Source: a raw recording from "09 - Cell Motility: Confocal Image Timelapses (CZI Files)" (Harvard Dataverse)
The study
Live cells with a constitutive red reporter were imaged hourly in hydrogels (3D culture inferred) under three conditions: Control, Stiff and CondMed (inferred: untreated, gel stiffening, conditioned medium). Each had three gels and three fields per gel, in four sessions. Species, cell type and gel composition are not stated.

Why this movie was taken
It is one recording of many, made for cell tracking: Stiff, gel 1, field 1. Left (grey): red reporter, maximum projection of 27 confocal planes (nominal step 5.67 µm). Right: the same signal in red over brightfield (middle plane only), used to track gel drift. 10 frames, 1 h apart, labelled hours 15-24; what hour 0 marks, and treatment timing and dose, are unknown. Field 639 µm wide per panel; 10x/0.30 objective. Contrast is fixed within the movie; the brightest parts saturate. Drift is uncorrected, so motion shared by the whole field is gel or stage drift. Cells can brighten or fade by moving through the imaged depth. Brightfield also shows objects outside that depth, so lack of red does not mean lack of reporter. Large round outlines are unidentified.

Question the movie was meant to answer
Do the cells move or change shape in the gel over these hours, and how much, once shared drift is discounted?

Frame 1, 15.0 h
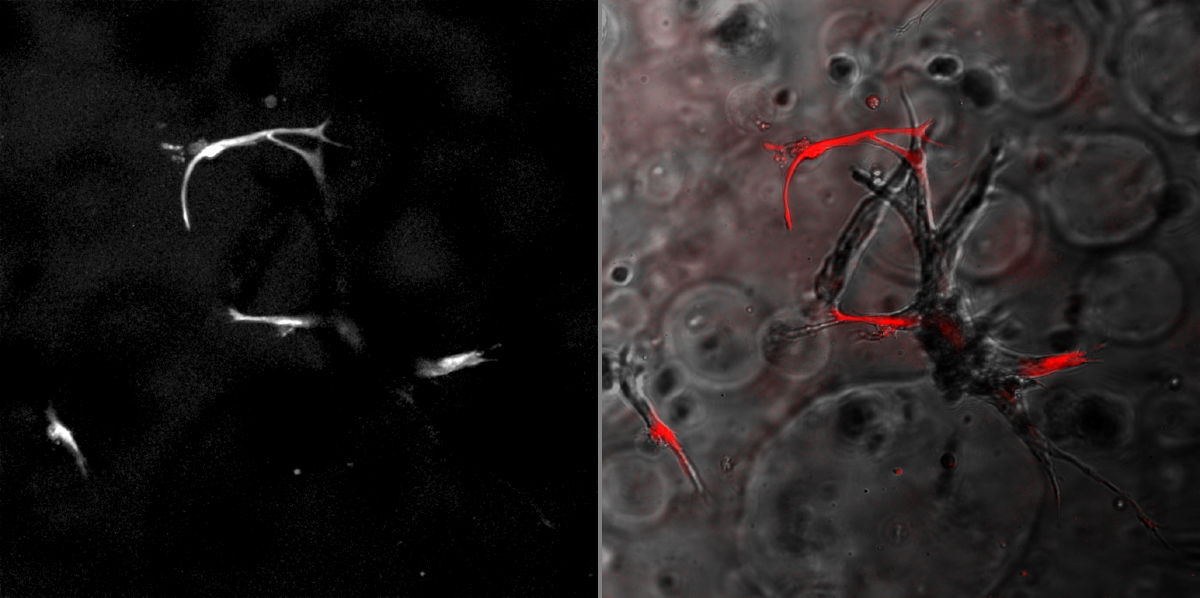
These are living cells embedded in a hydrogel, where a cell can change place only by extending protrusions, gripping the matrix and pulling with actomyosin while squeezing through the mesh or cutting it with proteases. In other 3D cultures, a stiffer or denser gel can strengthen grip yet hinder passage. This recording from the Stiff condition asks whether the cells still travel or reshape; one movie cannot isolate the effect of stiffness.

The cells are already well spread, so they have had room to extend, whatever hour 0 marks. The constitutive reporter fills long, polarised, mesenchymal-looking bodies. The largest arches for roughly 250 µm, with a thick body, a curved tapering process on one side and a forked, splayed end on the other; it may be one cell or two overlapping. Beaded fragments beside its body could be shed material, a thin process or a neighbour. Three shorter cells, about 70–100 µm long, are spindle-like, and some have frayed ends that are probably protrusions.

In brightfield, a dense, probably multicellular cluster sends out thick branches. Two shorter cells lie against it and the arched cell's fork meets one branch, perhaps using them as tracks. Direction of travel cannot yet be judged.

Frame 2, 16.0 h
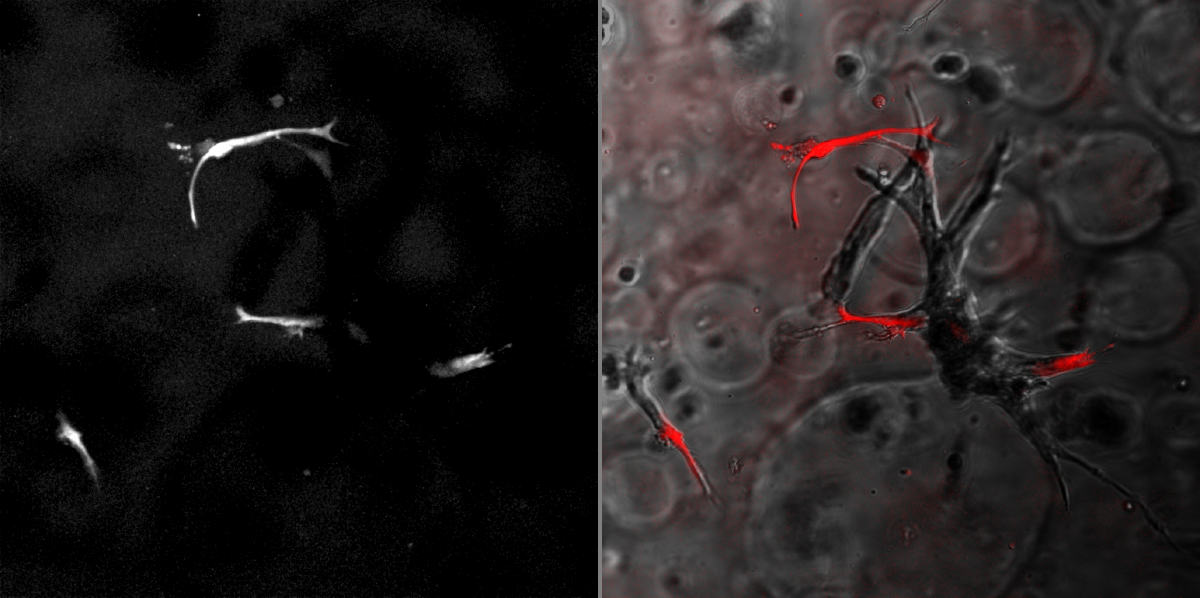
The cells hold their positions through this hour, probably because their existing grips on the gel and on the branches remain in place. The whole field, including the cluster and background particles, slides together by roughly 8 µm. Once that shared drift is discounted, the arched cell's body, curved tip and upper fork keep nearly the same places, and so do the two cells against the cluster.

The arched cell's lower fork arm fades where it follows the branch. The cell could be withdrawing or thinning that arm, but a thin outline persists in brightfield, and reporter also weakens in the cluster and the cell on its far side. A small depth shift is therefore at least as likely. The isolated spindle cell shows reporter roughly 10 µm farther along its process, perhaps from cytoplasm flowing forward or from tilt in depth; it has not clearly travelled.

The beaded fragments stay beside the arched cell, their origin still unresolved.

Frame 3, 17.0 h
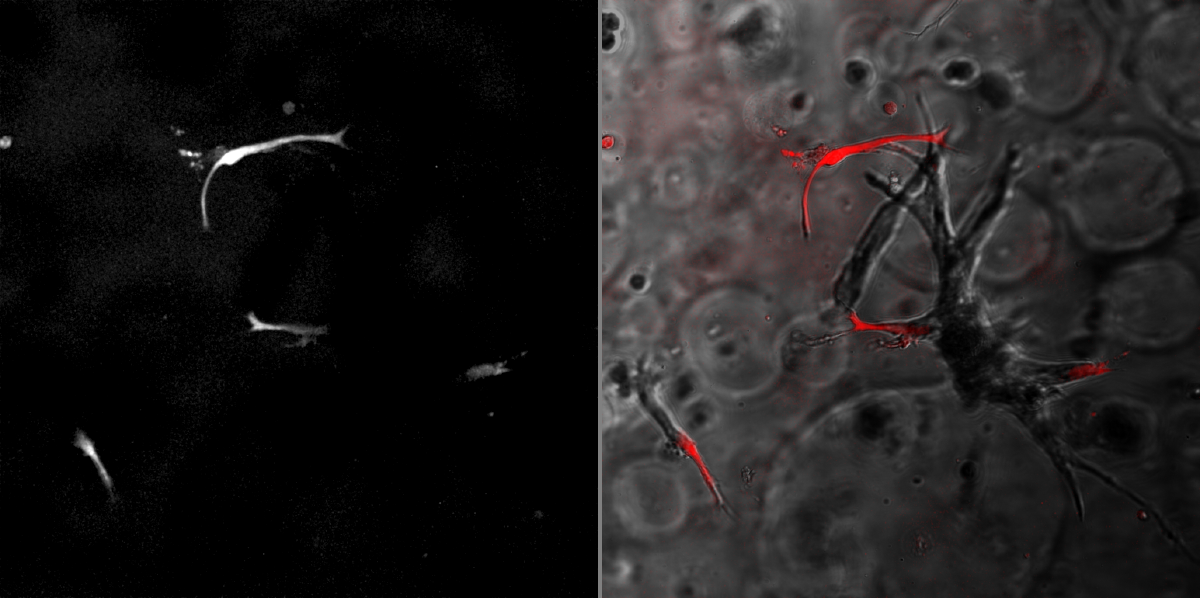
The cells stay anchored for another hour, each keeping its polarised shape, so any pulling is probably balanced by adhesions that hold at both ends. The cluster, its branches and background particles shift together by roughly 14 µm. Relative to them, the arched cell's body, curved process and upper fork barely move, and the two cells against the cluster also stay put.

Reporter weakens further in the lower fork arm, the cluster, the cell beyond it, and the cluster-facing end and frayed side of the nearer cell. The arm and frayed edge keep their brightfield outlines, so separate retractions are unlikely. Diffuse signal across the gel halves in the same hour, so part of the fading is lower detection everywhere. A depth shift could explain why some processes lose more than others.

The isolated spindle does not clearly creep. Its reporter recedes by almost 10 µm at the end nearest its dark brightfield process, while the leading end keeps pace with a particle beside it; the gel here slides slightly farther than the rest of the field. The beaded fragments remain beside the arched cell.

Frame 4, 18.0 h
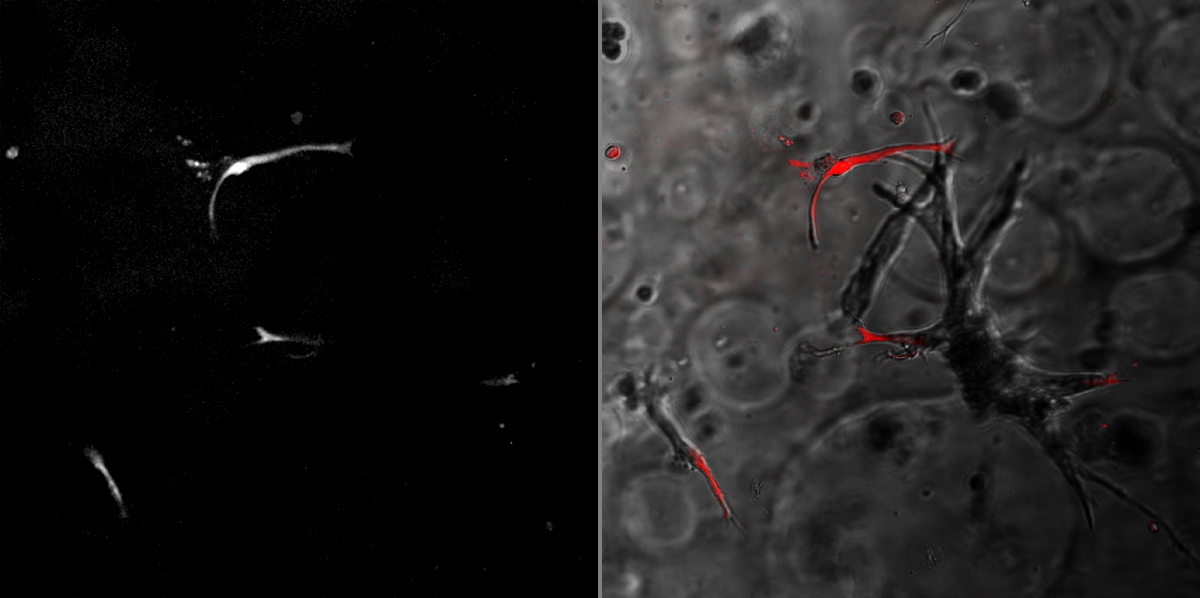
The cells hold their grip for another hour, and even the isolated spindle, the one candidate for real movement, barely advances. The gel slides as a whole by roughly 14 µm, and relative to it the arched cell's body and the forked end of the cell against the cluster stay put. The gel around the spindle slides 2–3 µm farther than the average, along the cell's own axis, which imitates crawling. Against a particle beside it, the reporter's leading end gains about 4 µm this hour and roughly 10 µm since 15 h, while the trailing end has receded by more than 20 µm. That fits reporter being lost from the rear, cytoplasm flowing forward or tilt in depth better than travel of the whole cell.

Reporter weakens further in the arched cell's curved tip, the neighbour's cluster-facing half and the cell beyond the cluster. The tip and the neighbour keep their brightfield outlines, so retraction is unlikely there. Diffuse signal across the gel drops to about a quarter in the same hour, so detection is falling everywhere. The beaded fragments and the thick body dim less than the thin processes, which leaves room for a depth shift as well.

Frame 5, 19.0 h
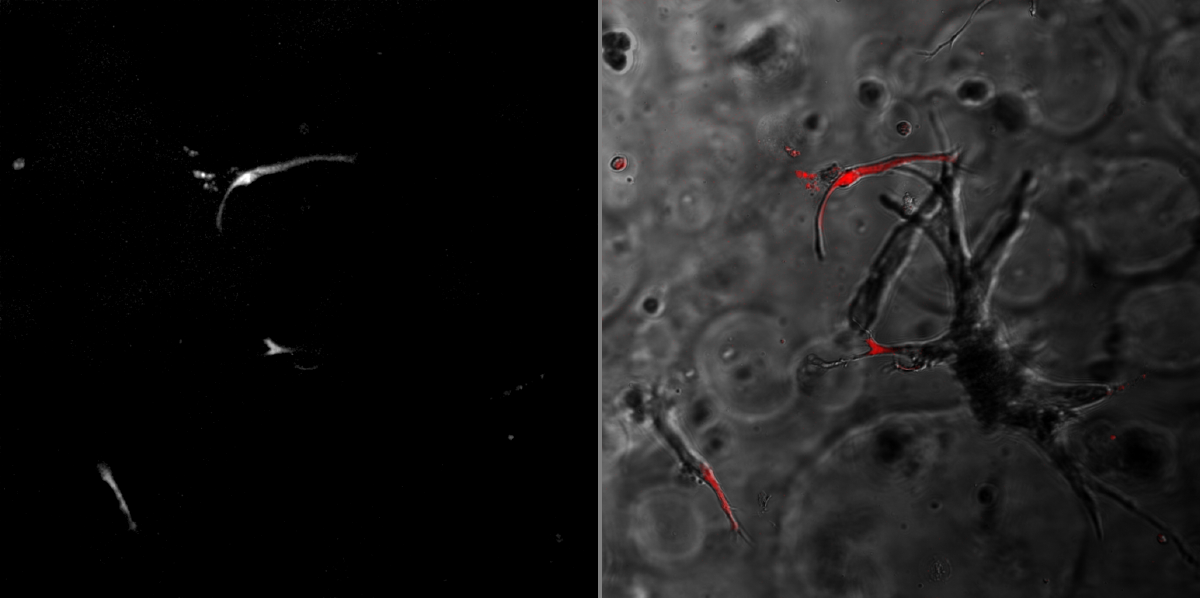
The cell beyond the cluster appears to let go of the gel at one of its outer prongs and pull it in. At 18 h a dark prong still ran outward from its broad end; by 19 h the outline ends in a blunt, rounded edge 25–30 µm nearer the cluster. Nearby particles keep their focus, so a release of adhesion followed by contraction is plausible, although tilt of this cell out of the brightfield plane could mimic it. A faint beaded strand still reaches outward beside the lost prong, and the cell's reporter is almost gone.

The other cells remain anchored. The field slides by roughly 14 µm, and after discounting this the arched cell's body, curved process and fork keep their outlines, as does the forked end of the cell against the cluster.

The isolated spindle's reporter recedes perhaps 5 µm at the end nearest the dark brightfield process, while its leading end keeps pace with the gel beside it, so it is not crawling. Fine side spikes become visible near its leading end.

Reporter also recedes by roughly 15–20 µm in the arched cell's curved process and from much of the neighbour's cluster-facing half, yet both outlines persist. Diffuse signal falls further, so lower detection as well as depth probably contributes.

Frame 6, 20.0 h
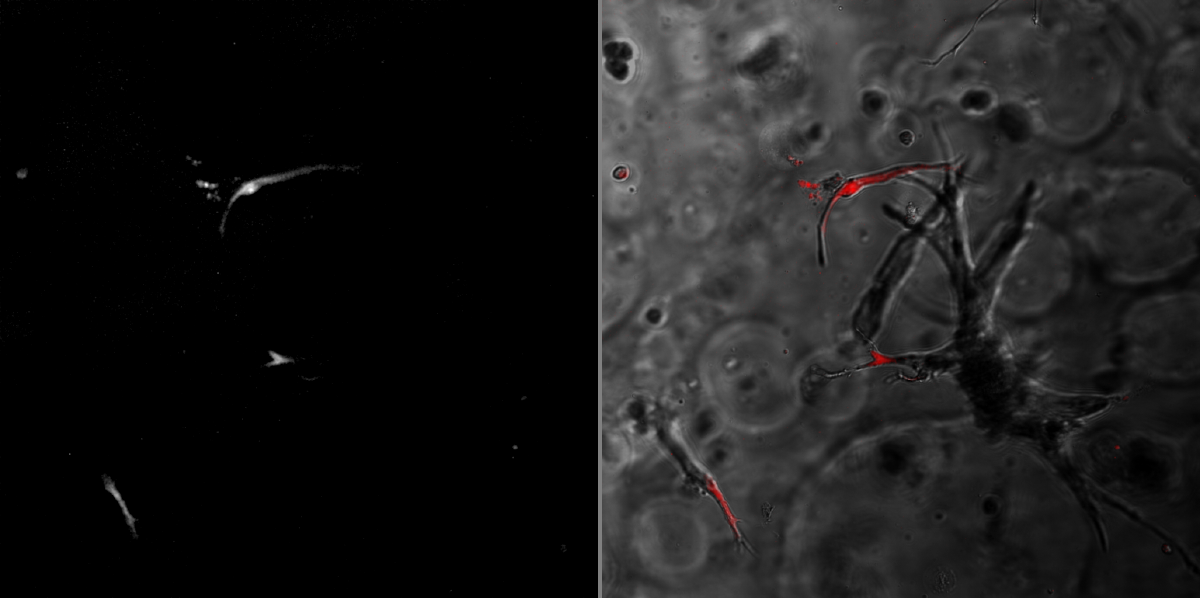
The cells still hold their ground while reshaping fine processes. The isolated spindle pushes a short side spike, just a few micrometres long, out near its leading end, and this time the spike contains reporter, so cytoplasm has entered it, probably through local actin growth. Its frayed brightfield tip moves only with the gel around it, so the spike brings no travel.

The arched cell's curved process may be shortening slightly, perhaps because the cell is pulling on it or its far grip has loosened. The field slides together by roughly 11 µm; the arched body and beaded fragments follow, while the tip of that process ends about 4–5 µm closer to the body. This is one small step, so it is not yet a retraction, and a tilt in depth could mimic it.

The cell against the cluster keeps its forked shape, and the cell beyond the cluster stays blunt where its prong was lost.

Reporter also dims along the arched cell's fork side and in the neighbour's cluster-facing tail, although their outlines persist. The beaded fragments dim a little too and diffuse signal is nearly gone, so general loss of detection probably acts together with depth.

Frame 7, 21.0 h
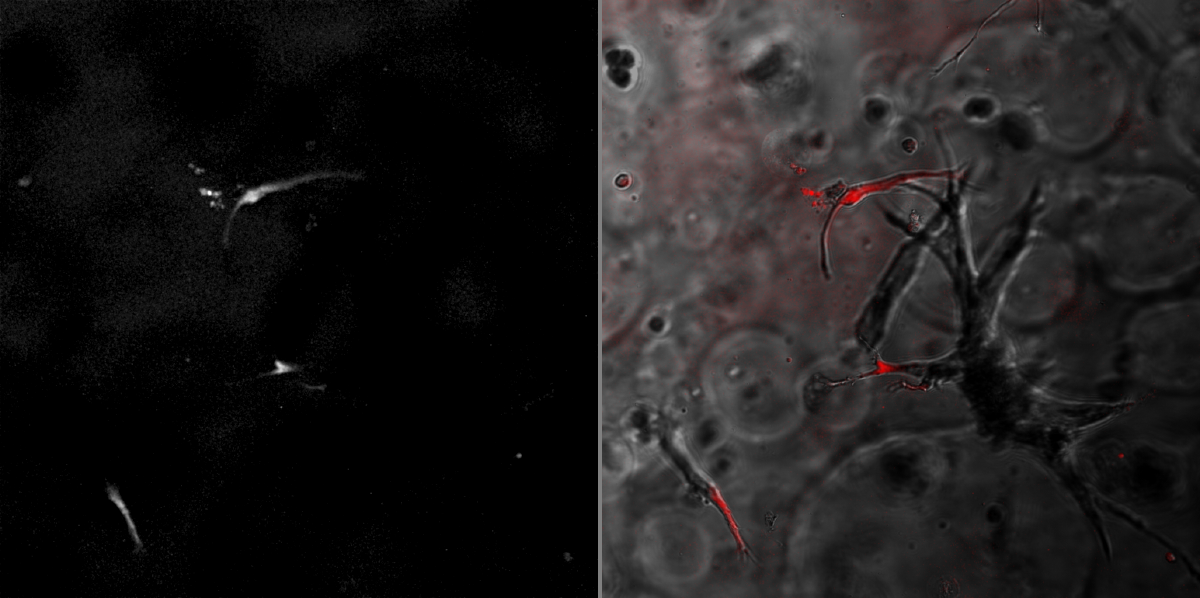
A branch of the cluster may be reaching toward the arched cell. Its short finger was blunt an hour ago; now a fainter, tapering extension runs about 20 µm beyond it toward the arched cell's underside. Actin-driven outgrowth would fit, as would a process tilting into the brightfield plane, although a particle beside it keeps its focus. The extension shows no detectable reporter.

The arched cell appears to let its curved process out again, by a new push at the tip or by relaxing its pull on a held end. The field slides together by roughly 9 µm and the cell body follows, but the brightfield tip ends about 5–7 µm farther from the body than drift predicts. This reverses the small shortening at 20 h.

The cell against the cluster stays put, and reporter reappears in its thin outward process and in the nearby curved strand. These are probably gains in detection rather than growth or expression: diffuse signal rises across the gel in the same hour and faint round objects become visible. The isolated spindle has drawn its reporter-filled side spike back in, or it has tilted away, despite the better detection. No cell body has clearly travelled.

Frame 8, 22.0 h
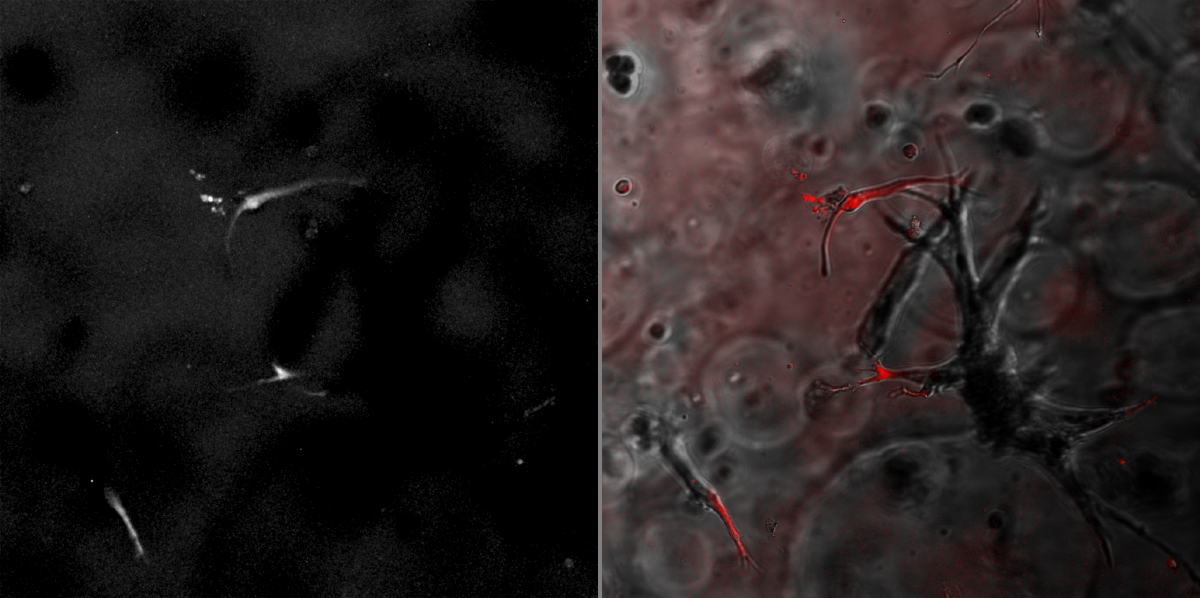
The arched cell probably pulls in its curved process again around a fixed body: its brightfield tip ends about 10 µm nearer the body, while the body and beaded fragments follow a shared drift of about 7 µm. The last hour's extension is thus reversed, either by contraction or by tilt in depth.

The cell beyond the cluster seems to be refilling an existing strand. Its dark brightfield outline now reaches roughly 15 µm farther along it, and a frayed streak of reporter appears there, but the outer end stays close to where a faint strand already ended an hour ago. Cytoplasm flowing into a thin process, or a focus change, therefore fits better than a new process pushed into the gel. Diffuse signal rises again, so better detection probably adds to the streak.

The cluster's extension toward the arched cell persists and darkens near its far end, so it is more than a single-frame flicker.

The cell against the cluster holds its place, with another short, thin prong visible between the arms of its fork. The isolated spindle's reporter gains perhaps 4–6 µm at the tip as detection improves, too little to call crawling. Reshaping is thus confined to processes, with no cell body clearly travelling.

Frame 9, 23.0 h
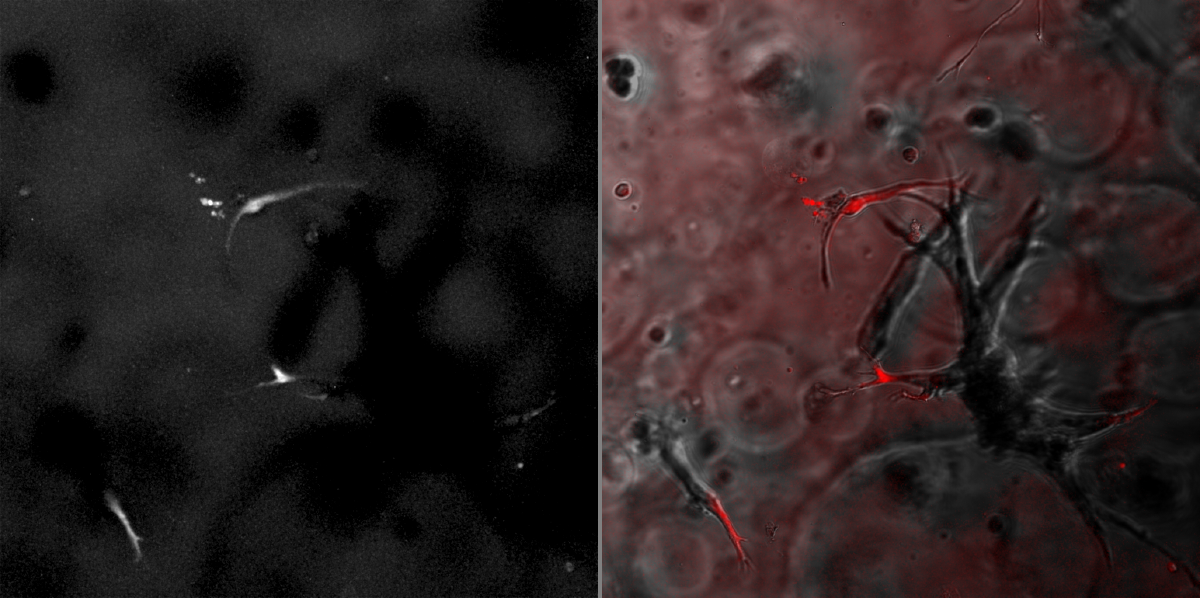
The cells keep reshaping their thin processes around anchored bodies, with no net travel. The field slides together by only about 4 µm. The arched cell's body follows it, but the tip of its curved process ends about 9 µm farther out, nearly cancelling last hour's shortening. That alternation fits a process repeatedly pulled in and let out, or tilting in depth, better than steady growth or retraction.

The isolated spindle holds its place but puts out a side spike near its leading end, in the same spot as at 20 h. It is clear in brightfield and filled with reporter, so it is probably a real protrusion probing the gel.

At the top edge, another cell's thin process loses its bent end segment, so its tip lies about 13 µm farther back. Probably the cell draws it in, though it may have tilted out of the brightfield plane. It shortens while the arched tip lengthens, so one change of focus shared by the field would not readily explain both.

On the far side of the cluster, the refilled strand gains no length. Reporter now fills it roughly 30 µm nearer the cluster, probably from better detection, since diffuse signal rises again. The cluster's extension toward the arched cell remains.

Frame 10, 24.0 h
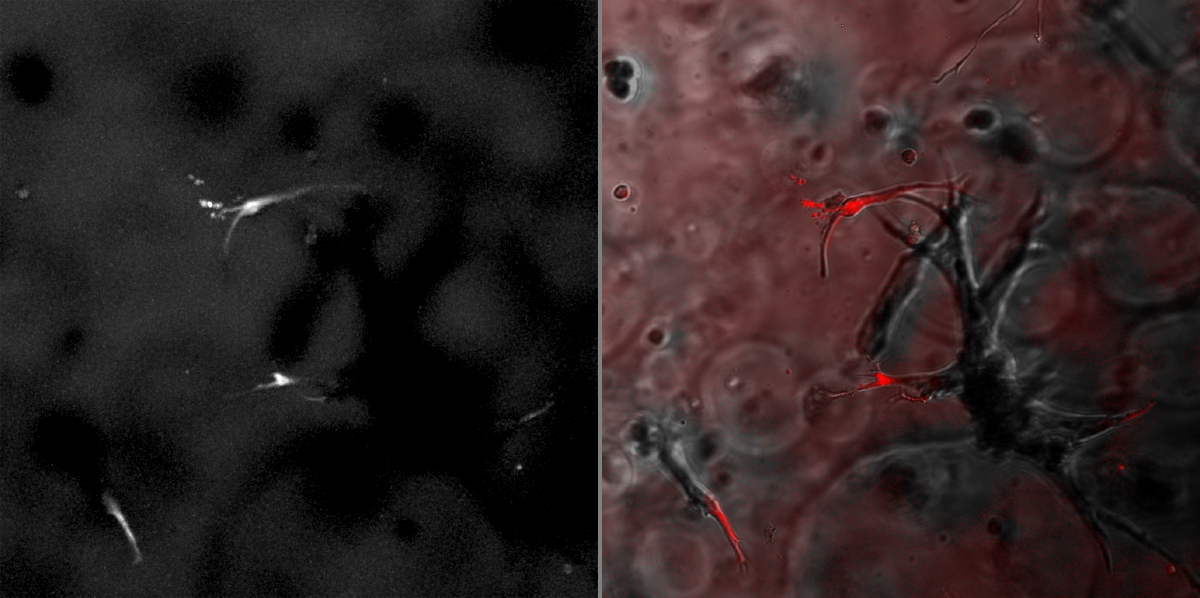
The cells end the series as they spent it, with bodies held in place and only processes changing. The arched cell now shows a strand of reporter about 20 µm long, running from its body toward the beaded fragments. Nothing stood above the background there an hour ago, and diffuse signal has barely risen since, so cytoplasm has probably entered a new or collapsed process, unless that process tilted into the imaged depth. This supports a physical link to the beads without proving they belong to the cell. The body also brightens.

The gel slides just 2 µm or so. Relative to it, the arched cell's curved brightfield tip ends roughly 12 µm nearer the body, again reversing last hour's extension. The isolated spindle's side spike has lost its reporter, so it has probably been withdrawn.

The cell against the cluster appears to draw in its short upper prong by about 7 µm, perhaps by contraction, while its body barely shifts. Beyond the cluster, the process keeps its outline as reporter recedes about 20 µm at the near end, so last hour's gain there was probably detection or depth.

Across these nine hours, no tracked cell body clearly migrates; the cells reshape locally. Fibroblasts in collagen likewise extend and retract processes on the spot without migrating [PMC2764386]. Without Control, this cannot be attributed to stiffness.

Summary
These mesenchymal-looking cells are anchored in the gel by long processes, and their pull is probably balanced by adhesions at several sites. A dense, branched and probably multicellular cluster shares the field; two reporter-filled cells lie against it and the arched cell's fork meets a branch. From 15 to 24 h the gel slides roughly 70 µm near the arched cell and almost 90 µm beyond the cluster, mostly by 21 h, and the cell bodies ride with it.

From 16 to 20 h reporter fades from processes whose brightfield outlines mostly persist, while diffuse signal almost vanishes and then rises past its starting level. The same dip and rise occurs in two other Stiff and two Control fields, so much of it is detection, not expression. Control cells regain their reporter but this gel's cells mostly do not, so a depth shift probably adds to it here.

Processes do change. The cell beyond the cluster loses a 25–30 µm prong at 19 h and later refills a neighbouring strand; a branch of the cluster gains a lasting extension of about 20 µm toward the arched cell at 21 h; the arched cell's curved tip swings in and out from 20 to 24 h; the isolated spindle shows a side spike at 20 and 23 h; and a strand joins the arched body to its beads at 24 h.

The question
The movie answers this partly. Discounting drift, no tracked cell body clearly migrates: at 15 and 24 h, the arched cell's body lies within about 2 µm of where nearby particles predict, and the forked cell stays beside the same branch. The isolated spindle's body moves with the particle beside it; its reporter front gains about 10 µm by 18 h and its trailing end fades, which is not convincing crawling.

Shape change is limited to processes: about 4–13 µm per hour in the arched tip, up to 25–30 µm for the lost prong. These exceed the roughly 1 µm hourly scatter of a nearby particle, but tilt in depth could still mimic any of them. Fading reporter and hourly sampling could hide other movements. In collagen, fibroblasts also extend and retract processes on the spot without migrating [PMC2764386]. One Stiff field cannot show what stiffness does.

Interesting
1. Beaded fragments beside the arched cell outlast its fading processes, dimming only moderately and recovering, and a strand clearly links them to the body at 24 h. They could be a beaded process, retraction-fibre remnants or shed vesicles. Confidence is high that they persist, low on identity. Membrane labelling with high-resolution, minute-scale imaging, plus a death marker, would test this.

2. Cells align with or touch the cluster throughout, and one branch appears to extend toward the arched cell from 21 h, which could mean they use branches as tracks, emerged from the cluster or are being joined to it. The contact is moderately sure in projection; its function is a guess. Nuclear, junction and lineage labels, with earlier imaging and full-depth brightfield, would distinguish these.

3. The drift is not uniform: the gel also stretches smoothly by about 2–3% across the field. Two other Stiff fields stretch by about 1–4%, while two Control fields change by under 1%. Swelling or relaxation of the stiffened gel would fit this smooth pattern better than local pulling by cells; tilt could mimic part of it. In other hydrogels swelling varies with stiffness and is itself a mechanical stimulus to cells [PMC9036035], so it could confound the comparison. Confidence is moderate that the stretch is real, low on its cause. Embedded beads tracked in 3D, with cell-free gels and myosin inhibition, would test it.

